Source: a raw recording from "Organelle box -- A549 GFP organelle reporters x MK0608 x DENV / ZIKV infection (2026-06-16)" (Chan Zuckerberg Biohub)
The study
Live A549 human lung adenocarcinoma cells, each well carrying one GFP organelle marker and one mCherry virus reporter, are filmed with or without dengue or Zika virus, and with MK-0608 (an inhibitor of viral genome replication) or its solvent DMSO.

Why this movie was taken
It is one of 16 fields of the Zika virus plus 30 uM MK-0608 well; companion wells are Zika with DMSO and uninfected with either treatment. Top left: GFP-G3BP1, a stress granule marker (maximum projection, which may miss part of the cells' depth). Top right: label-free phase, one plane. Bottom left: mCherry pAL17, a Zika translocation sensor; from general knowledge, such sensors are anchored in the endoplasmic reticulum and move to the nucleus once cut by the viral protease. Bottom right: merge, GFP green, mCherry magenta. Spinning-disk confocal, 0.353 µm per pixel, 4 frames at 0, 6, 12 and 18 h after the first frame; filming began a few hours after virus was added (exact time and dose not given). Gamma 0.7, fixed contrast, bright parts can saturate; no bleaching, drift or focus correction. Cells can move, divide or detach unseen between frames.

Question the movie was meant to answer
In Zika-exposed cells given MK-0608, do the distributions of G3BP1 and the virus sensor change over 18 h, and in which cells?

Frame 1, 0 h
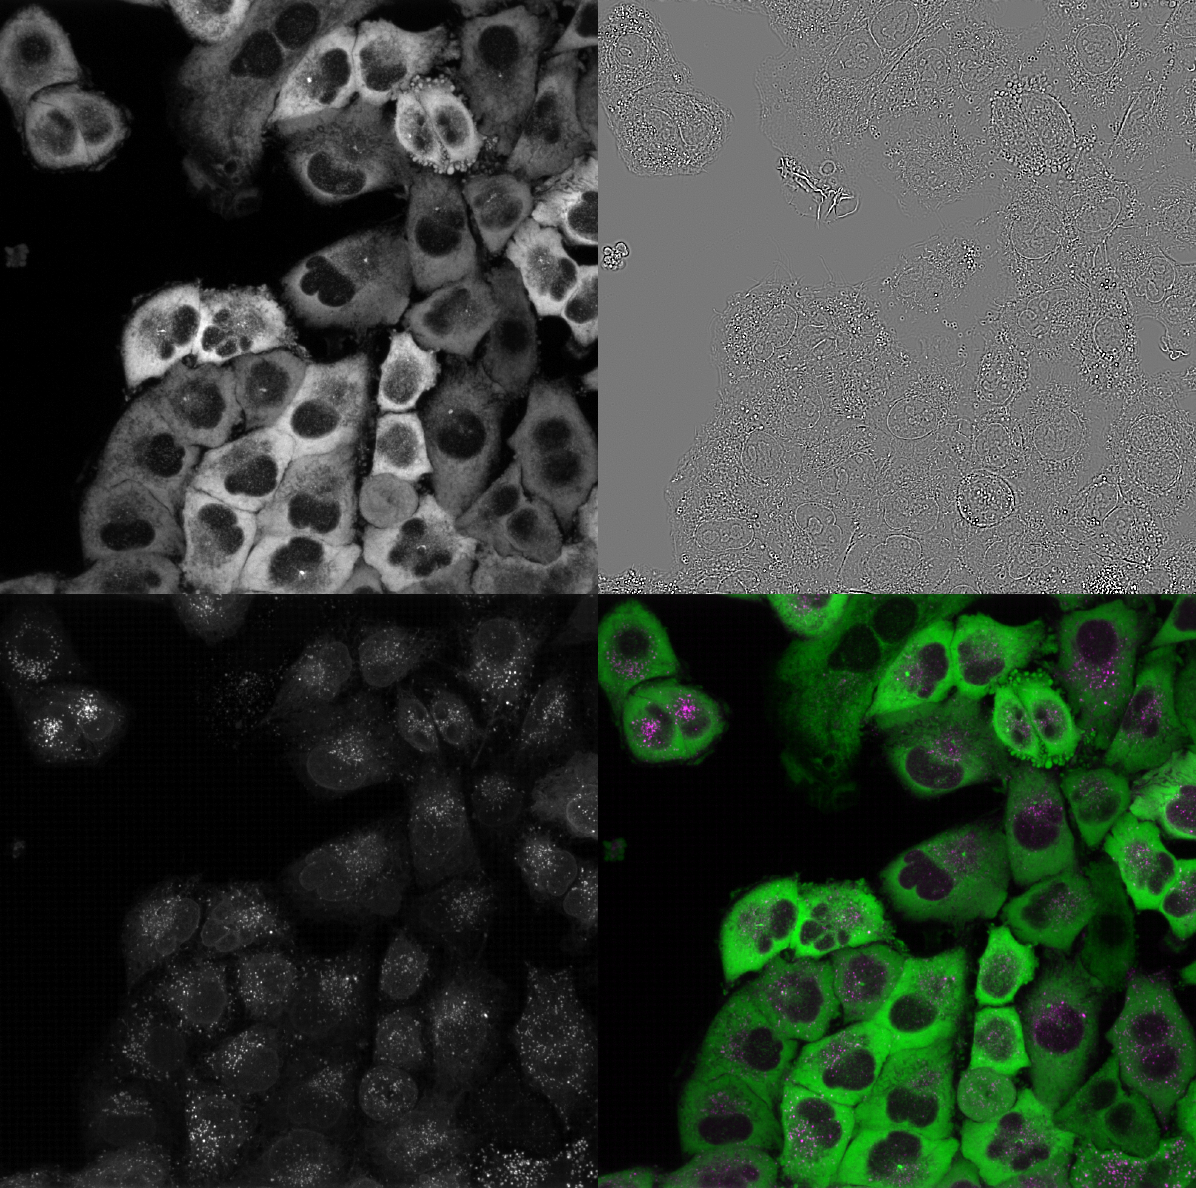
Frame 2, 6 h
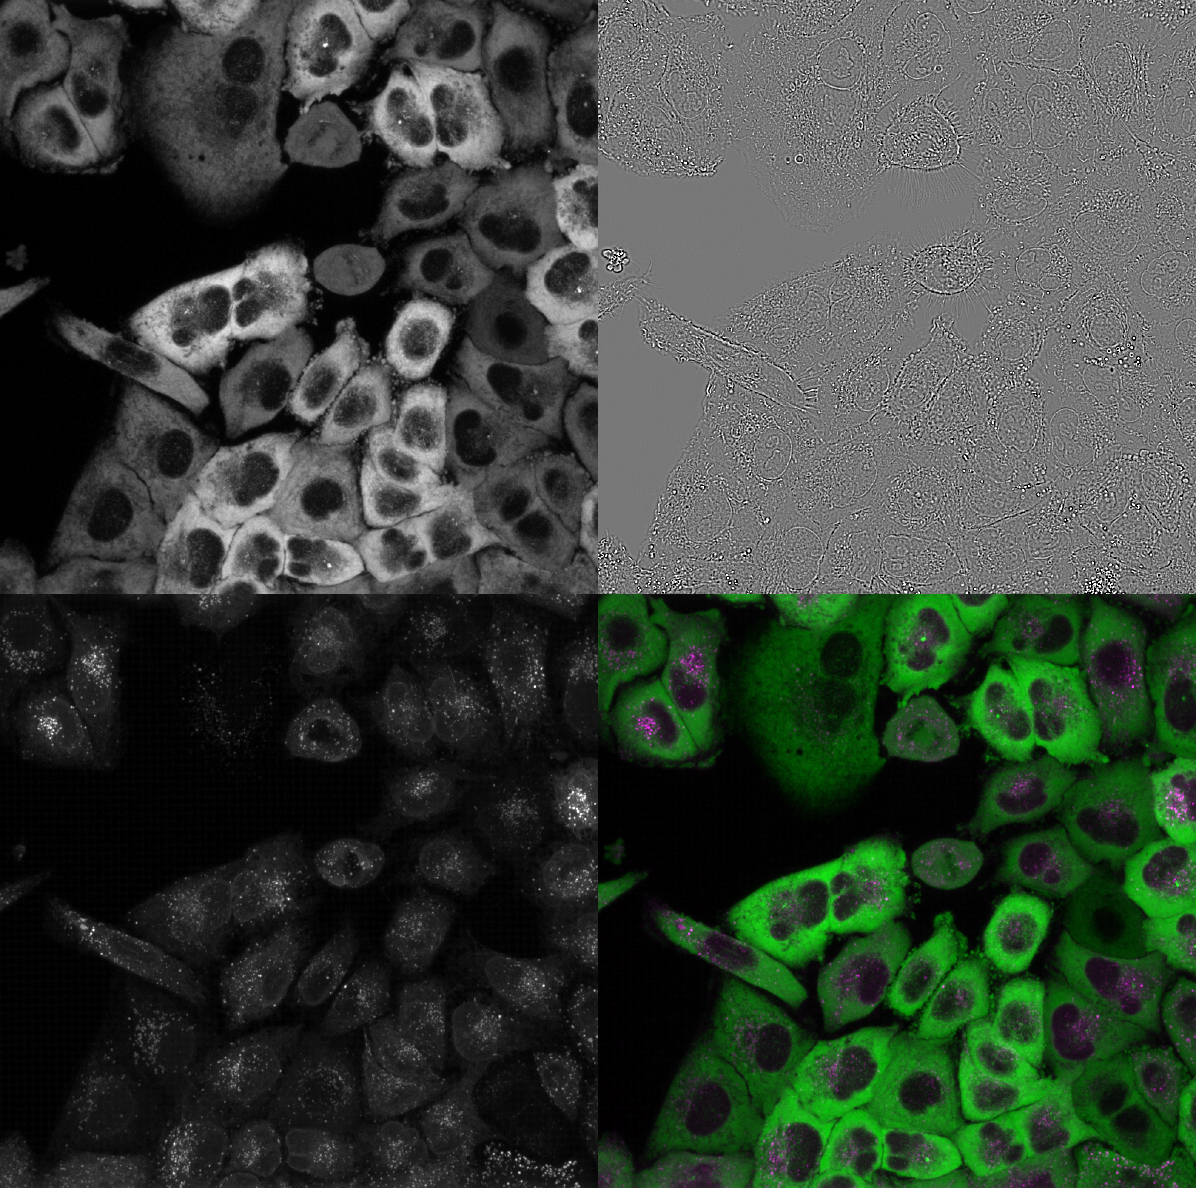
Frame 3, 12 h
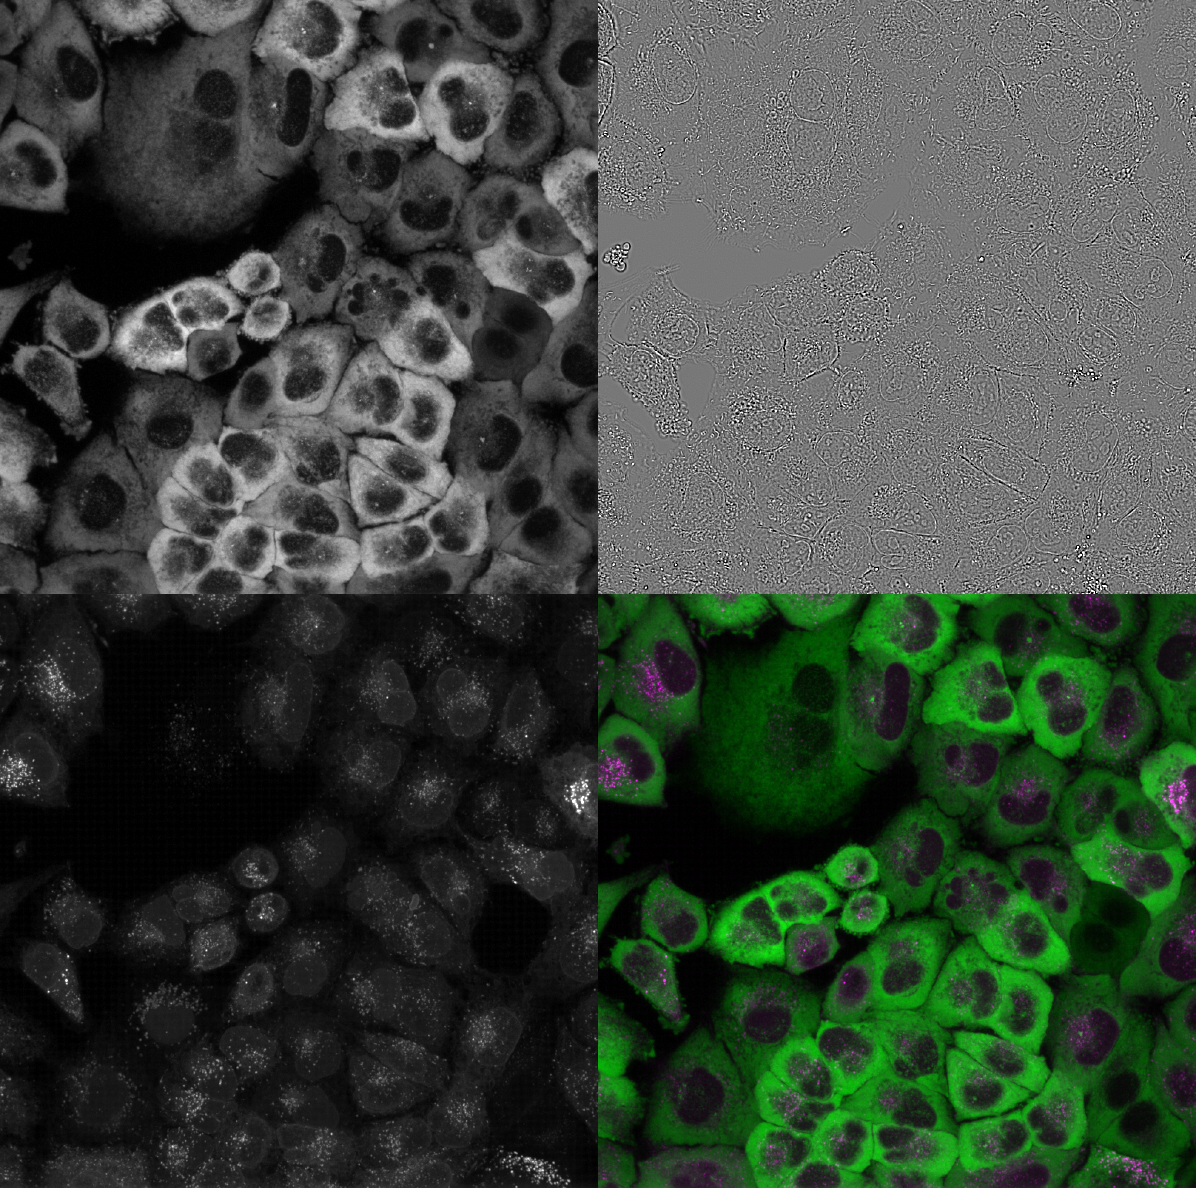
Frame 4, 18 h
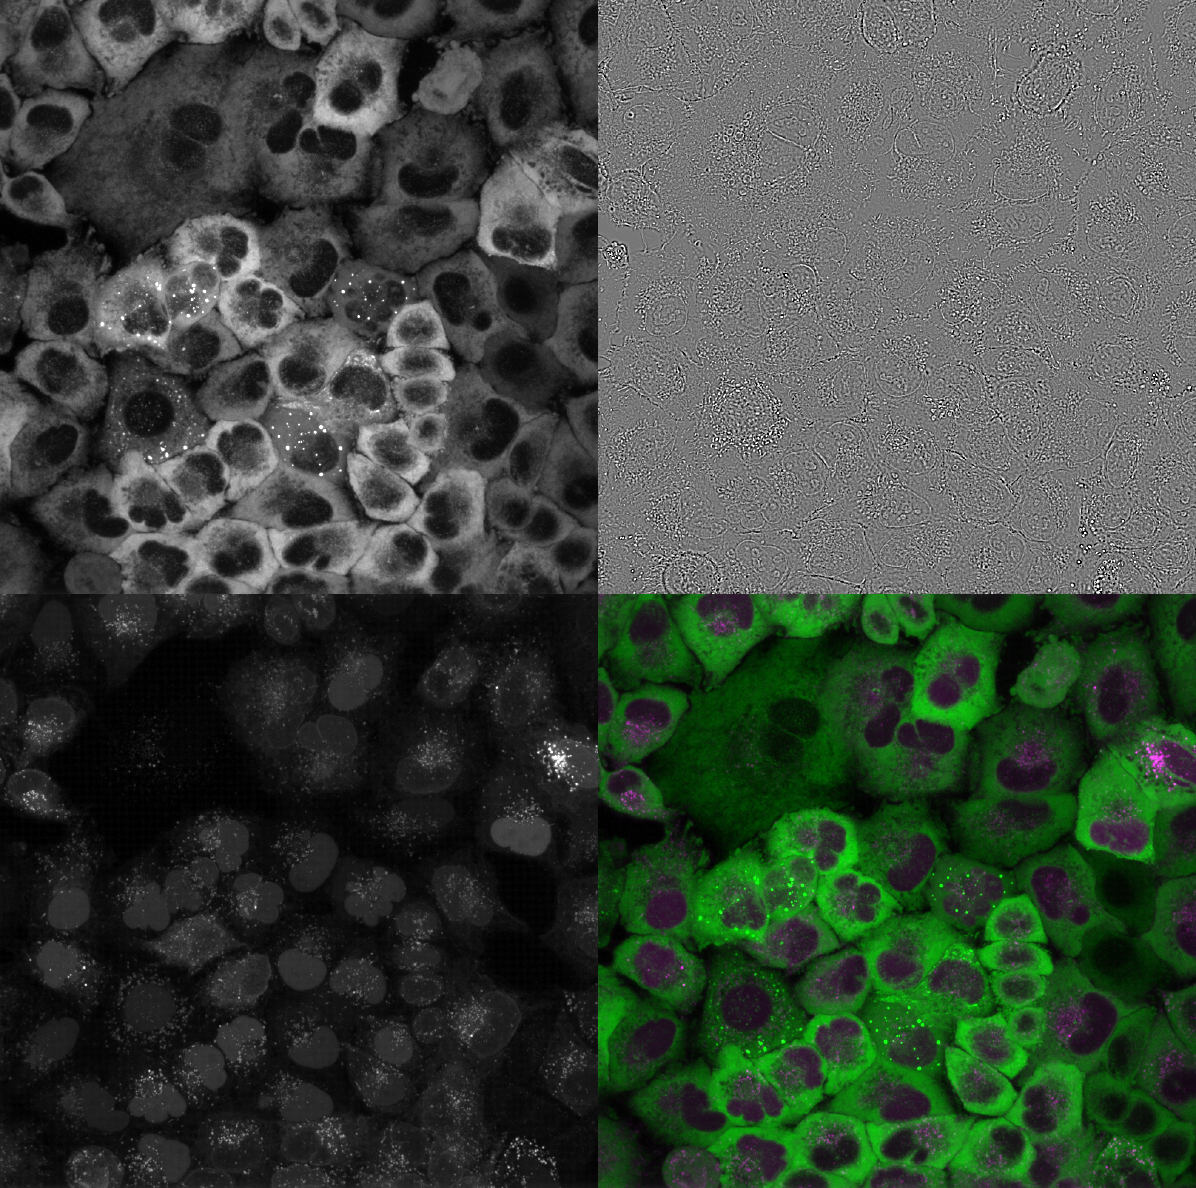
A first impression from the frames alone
Stress granules occur only within a subset of sensor-positive cells, and the strongest sensor nucleus is in a granule-free cell. Seen: at 18 h about six cells hold many G3BP1 granules, all with sensor-filled nuclei at ordinary levels. The cell with the brightest, lobed nucleus near the opposite colony side has smooth, bright cytoplasmic G3BP1. By position, two granule cells had begun to fill at 12 h without granules. Known: Zika can both activate PKR and suppress granules. Inference: granules may mark a window of intermediate or recent infection, with suppression at higher viral protein load, so the relation to protease activity may rise and then fall. Alternatives are transient granules missed at 6 h sampling, differing sensor expression, or cell-to-cell differences in PKR. One very bright cell is thin evidence.

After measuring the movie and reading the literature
Only some Zika-sensor-positive cells show stress granules
In a Zika-exposed, drug-treated culture, 5 of 34 scored cells whose virus sensor had moved to the nucleus showed stress granules at 18 hours, and across three fields of that well sensor brightness did not predict which cells they were.

The first reader's description holds. At 18 h five cells in this Zika plus MK-0608 field carry many G3BP1 granules, a sixth is ambiguous, and all five have sensor-filled nuclei. Twenty-nine other scored cells with nuclear sensor have none, so granules mark 5 of 34. The brightest scored nucleus is in a granule-free cell. Granule-like objects run 59, 41, 39, 115 over the frames, against 39, 56, 36, 26 in an uninfected MK-0608 field, so the rise is not noise.

The rise-then-fall interpretation fails in its own well. Among 84 cells with nucleus/cytoplasm ratio of at least 3 in three MK-0608 fields, granules are unrelated to nuclear signal (p=0.98) or ratio (p=0.77), and in D_6_11 the three brightest nuclei are all granule cells. One bright cell here is a draw from a granule-free majority.

The vehicle well speaks partly for it. In C_6_11 the five brightest nuclei are granule-free and 1 of 10 cells in the top ratio fifth has granules; the fall holds among 46 translocated cells (p=0.0016). Dropping those five cells removes the brightness relation (p=0.48) but not the ratio relation (p=0.02). C_6_5 gives only a trend (p=0.07). These nuclei are compact, so condensation or sensor expression may contribute, and the ratio is inflated near the display black point.

Whether granules are a passing phase is open. My first count of 16 of 16 persisting cells was hand-picked. Unselected, 18 of 29 and 14 of 25 granule sites in the two vehicle fields still had granules at 18 h, against about a third of random sites; 4 and 5 had none nearby even with movement allowed. That is modest persistence plus possible losses. In the MK-0608 fields 1 of 4 sites persisted.

I favour ordinary cell-to-cell differences in stress response. What is seen is the subset, the absence of a relation under MK-0608 and the fall in one vehicle field. Cause, including PKR or viral suppression, is untested. Maximum projection could hide faint granules but hardly make the 18 h rise.

The nearest paper I opened, PMC10830107, reports granules in 10% of Zika-infected A549 cells, nearly all p-eIF2alpha positive, with RNase L-knockout cells in its figure. Roth 2017 reports dengue load anticorrelating with arsenite granules and Zika foci in about 55% of Huh7. PMC10653888 finds p-eIF2alpha in only part of a Zika-infected A549 population. The record has no paper. Only the live per-cell pairing of sensor release with granules remains new. Limits: unblinded hand scoring, two infected wells, no correction for multiple tests.

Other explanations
1. First reader's rise-then-fall. As a static rule in the vehicle well (highest-sensor cells lack granules), about 30%: for, C_6_11 and the C_6_5 trend; against, no relation in 84 MK-0608 cells and the reversal in D_6_11. As a passing temporal window, about 15%, needing faster imaging: for, some 12 h granule sites have no granules nearby at 18 h (4 of 29 in C_6_11, 5 of 25 in C_6_5), which could be loss, movement or detachment; against, granules are found again at the same site more often than chance (18 of 29 and 14 of 25, against 34% and 32% for random sites), and bright cell E in C_6_11 (N/C 1.1, 2.3, 9.3, 21.1) shows no granules in any of four frames. The quadratic fit improves (C wells log likelihood -62.1 to -47.9; D6 -46.6 to -43.2), but the rising limb partly counts untranslocated, probably uninfected, cells.
2. Sensor expression or nuclear shrinkage, not protease load, makes nuclei bright: about 40% as a contributor. The bright C_6_11 nuclei are compact and often kidney-shaped. N/C is less sensitive to expression, but its denominator lies near the display black point in those cells (values up to 34), so it is inflated and noisy there.
3. Different G3BP1 tag level: about 5%; no difference in 5 of 5 fields.
4. Granules flickering between 6 h frames: about 20%, not testable here.
5. Not all puncta are stress granules: possible for some. A D_6_15 cell at 12 h had a bright perinuclear puncta rim with N/C 1.9, i.e. little translocation, and lacked it at 18 h (15 then 2 objects).
6. Imaging artefact for the granules themselves: <3%.

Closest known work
Nearest: PMC10830107 (opened). Same: G3BP1 granules in a subset (10%) of Zika-infected A549 at 24 h, nearly all p-eIF2alpha positive; the figure uses RNase L-knockout cells. Differs: fixed, no live protease sensor, no relation of granules to viral load in the passages read, no MK-0608. 

PMC5225315, Roth 2017 (opened). Same: granule-like foci in about 55% of Zika-infected Huh7; dengue NS5 level correlates negatively with arsenite-induced granules (caption of Fig S4D suggests this; figure not seen). So "more virus, fewer granules" is known in kind. It also cites sporadically oscillating granules in dengue-infected Huh7. Differs: fixed, arsenite, dengue for the correlation. 

PMC10653888 (opened). Same: late, mostly PKR-dependent p-eIF2alpha in part of a Zika-infected A549 population. Differs: no granule data in passages read. 

PMC5531678 (opened): 0% spontaneous granules in Zika-infected Vero; arsenite granules blocked. 

PMC6613768 (opened in part): fewer granules in Zika-infected Huh7. 

PMC11236161 (not opened; abstract): NS2B-PP1alpha inhibits granules. 

PMC9640912 (not opened; abstract): live protease-cleaved dengue reporter. 

Left as new: only the live pairing, per cell, of protease-sensor release with G3BP1 granules, with and without MK-0608.

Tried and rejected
Persistence: I first counted 16 of 16 position-matched granule cells in C_6_11 keeping granules from 12 to 18 h. They were chosen because a match was visible, and the 38 px circle can include neighbours. Unselected rerun: at the same site 18 of 29 clusters in C_6_11 and 14 of 25 in C_6_5 still had >=8 objects, against 34% and 32% of random sites; allowing 20 px movement 25 of 29 and 20 of 25, against 67% and 68%. MK-0608 fields: 1 of 1, 0 of 1, 0 of 2. So persistence is modest evidence in the vehicle well only, and not shown in the MK-0608 well.

Pooled permutation: MK-0608 granule cells are not enriched at middle nuclear brightness (p=0.58; N/C p=0.055); vehicle cells are (p=0.013; N/C <0.001); granule cells among the ten brightest vehicle nuclei 2 against 6.2 expected (p=0.007).

Automatic nuclear segmentation missed lobed nuclei, so hand-placed 7 px discs were used. A first script crashed after the main movie, rerun in a check. The zone/annulus ratio for the juxtanuclear patch is discarded: its annulus includes the dark nucleus.

Projection and display: GFP is a maximum projection that may miss depth, so faint or out-of-range granules could be missed and neighbours overlap; it cannot easily create the 18 h rise. Thicker, condensed nuclei could look brighter in mCherry. Gamma was inverted, but black-point subtraction inflates high N/C. Uninfected DMSO movies and D_6_2 were not opened (limit of five). No multiple-testing correction.

